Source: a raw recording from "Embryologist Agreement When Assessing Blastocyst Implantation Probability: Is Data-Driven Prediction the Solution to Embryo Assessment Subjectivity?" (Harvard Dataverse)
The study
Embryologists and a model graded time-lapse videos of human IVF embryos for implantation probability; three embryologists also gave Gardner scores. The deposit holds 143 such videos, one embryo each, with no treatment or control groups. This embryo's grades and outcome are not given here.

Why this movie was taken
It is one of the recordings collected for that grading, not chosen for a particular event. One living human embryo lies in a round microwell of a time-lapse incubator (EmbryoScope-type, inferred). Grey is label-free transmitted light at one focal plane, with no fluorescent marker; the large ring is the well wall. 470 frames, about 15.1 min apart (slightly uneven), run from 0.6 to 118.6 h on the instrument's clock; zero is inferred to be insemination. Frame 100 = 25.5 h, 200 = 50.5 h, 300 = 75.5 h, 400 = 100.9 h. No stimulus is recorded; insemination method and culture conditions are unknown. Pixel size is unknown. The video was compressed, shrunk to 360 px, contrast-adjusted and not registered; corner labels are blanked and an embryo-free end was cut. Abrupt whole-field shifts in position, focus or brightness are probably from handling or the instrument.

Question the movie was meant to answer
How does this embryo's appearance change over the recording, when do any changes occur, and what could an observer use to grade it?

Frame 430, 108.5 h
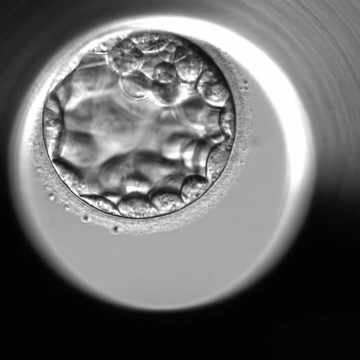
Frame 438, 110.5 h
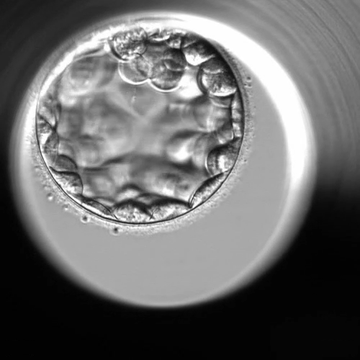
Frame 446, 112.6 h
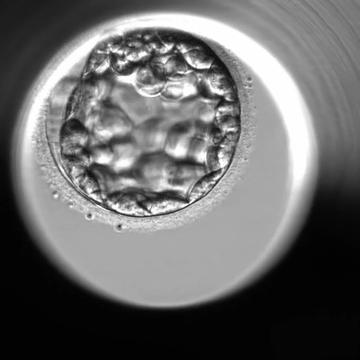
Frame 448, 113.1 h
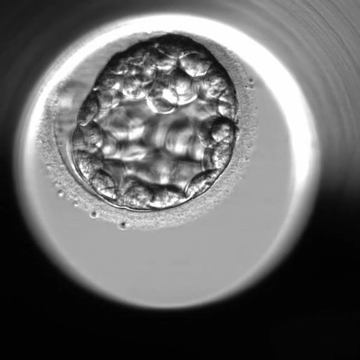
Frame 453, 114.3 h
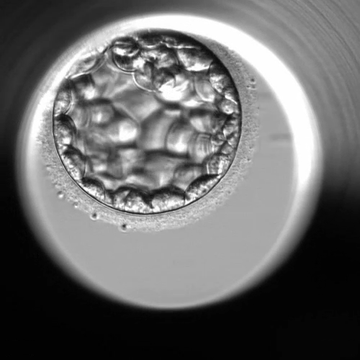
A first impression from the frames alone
Both late shrinkages detach the trophectoderm from the same wall sector, which had been the thinnest and lies against the well wall. At 110.5-111.8 h the wall beside the inner cluster on this side is drawn out to a very thin layer, while the opposite and lower walls keep thick, domed cells. At 112.6 h this sector pulls off the zona. It re-seats, and at 113.1 h it pulls off again more widely. Repeated use of one site suggests a local weak point, such as an overstretched or poorly sealed patch, or weaker attachment to the zona there, rather than an even contraction. The same side overlaps the well wall as the embryo swells, so external contact could add to the strain. The leak or contraction itself is inferred.

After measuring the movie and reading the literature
Blastocyst shrinks twice, peeling from one side
A human blastocyst shrank in two steps half an hour apart and both times its outer cells pulled off the shell mainly on the same side, but this movie cannot show whether that side was a weak or unusually thin patch.

First, what could not be tested. Wall thickness at the critical site, where fluid left, and how firmly cells held the shell cannot be measured here, and one embryo with two closely spaced events cannot show that a site is preferred.

An expanding human blastocyst presses its outer epithelium, the trophectoderm, against the zona. This one shrank twice in half an hour. Both times (2 of 2) the epithelium pulled off mainly on the left and upper-left. Displacement there was about 2.8-2.9 times that elsewhere, peaking in the same sector. The well was fixed to 0.2 px, so drift does not explain it.

Area fell about 19%, rose 1.8%, then fell 18%. Between the two, the epithelium moved outward locally while the zona moved inward; debris on the zona kept drawing together through frame 450. At 135 degrees the embryo was still flattened. The simplest reading is two steps of one episode, though a refill between 15-minute frames could be missed.

The claim that this was the thinnest wall is visually plausible over a narrow stretch, but that stretch lies on the bright well ring, where 17-18% of rim pixels are saturated. Glare and single-plane projection could create the impression. The gap also reached thick, domed cells.

One measurement went against my first reading. A smaller contraction at frame 405 looked one-sided by eye, and I took it as evidence against thinness. Measured, it was nearly even: 2.9-7.4 px in every sector, with a slight bias to the left and top. A persistent side is thus not shown, and marked one-sidedness appeared only after expansion, which leaves the thin-wall idea open.

Other movies help little. Two of three show one-sided separation by eye. FQPX_961 separates away from its wall contact; OYBM_756 is ambiguous; RTQO_777 shows no clear gap. Wall contact is therefore not needed in one embryo; nothing wider follows.

I favour an ordinary two-step contraction, at about even odds, over a weak patch or uneven attachment. Partial trophectoderm-zona separation, repeated collapse and proposed pressure-driven leakage are already described, most closely in PMC11247853, with sparse trophectoderm linked to contractions in PMC6334947. I found no open paper comparing detachment side with wall thickness, but the source paper was unavailable. What remains is a well-seen example with an untested cause. Focal stacks across many embryos would be needed.

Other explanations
1. Local thin or weak patch (first reader). For: 2 of 2 late events on that side; wall looks thin beside the cluster; earlier contraction with thick cells was nearly even. Against: thin look is under glare; gap includes thick cells; the detachment site does not show the leak site. Untested. About 20%.
2. Weaker TE-zona attachment on the left or a tether on the right (debris and notch near 0-15 deg, frames 448-450). For: right side moves least. Against: no measure of adhesion. Not separable from the best explanation. About 20%.
3. Strain from well-wall contact. For: overlap in projection, greatest when most expanded. Against: FQPX separates away from wall contact (1 of 2 one-sided cases; the other ambiguous). About 7%.
4. Imaging artefact. Drift or handling: lower-well registration moved 0.2 px or less, and TE and zona are seen as separate lines. Under 3% for the gap. The apparent thinness, however, could be produced by glare and single-plane projection.

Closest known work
Nearest: PMC11247853 (opened): collapse as separation of part or all of the TE from the zona; single and multiple collapses; proposed over-pressure, transient paracellular leak and re-sealing, and obstacles such as excluded blastomeres. Same: partial, repeated separation. Differs: in the passages read, no detachment side compared with thickness.
PMC6334947 (opened): fewer TE cells per area go with more contractions in thawed blastocysts; raises TE-cell distribution as an untested factor. Closest to the weak-patch idea.
PMC6993169 (opened): collapse over 50% volume, contraction below; 62 of 356 collapsed, 12 twice.
PMC6993166 (opened): contraction as TE-zona separation, 8.59-89.95% of area; cause unknown.
PMC10546075 (opened): meta-analysis; mechanism unclear.
PMC7961360 (abstract only): visco-hyperelastic equine zona.
Left as new: only the same-side description of two steps in one embryo.

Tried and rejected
My earlier claim that the frame 405-407 contraction used the same side and so refutes thinness: withdrawn after measurement showed it nearly even. My claim that reseating at 447 was only zona recoil: narrowed, since TE also moved outward locally and area rose 1.8%, above tracing repeatability. Circumferential thickness: abandoned because of glare and defocus. Treating 446 and 448 as independent trials: rejected (30 min apart, little net recovery). Registration on the right-hand crop: not used, because it contains zona debris. No clear zona breach seen, but the glare sector cannot be excluded.

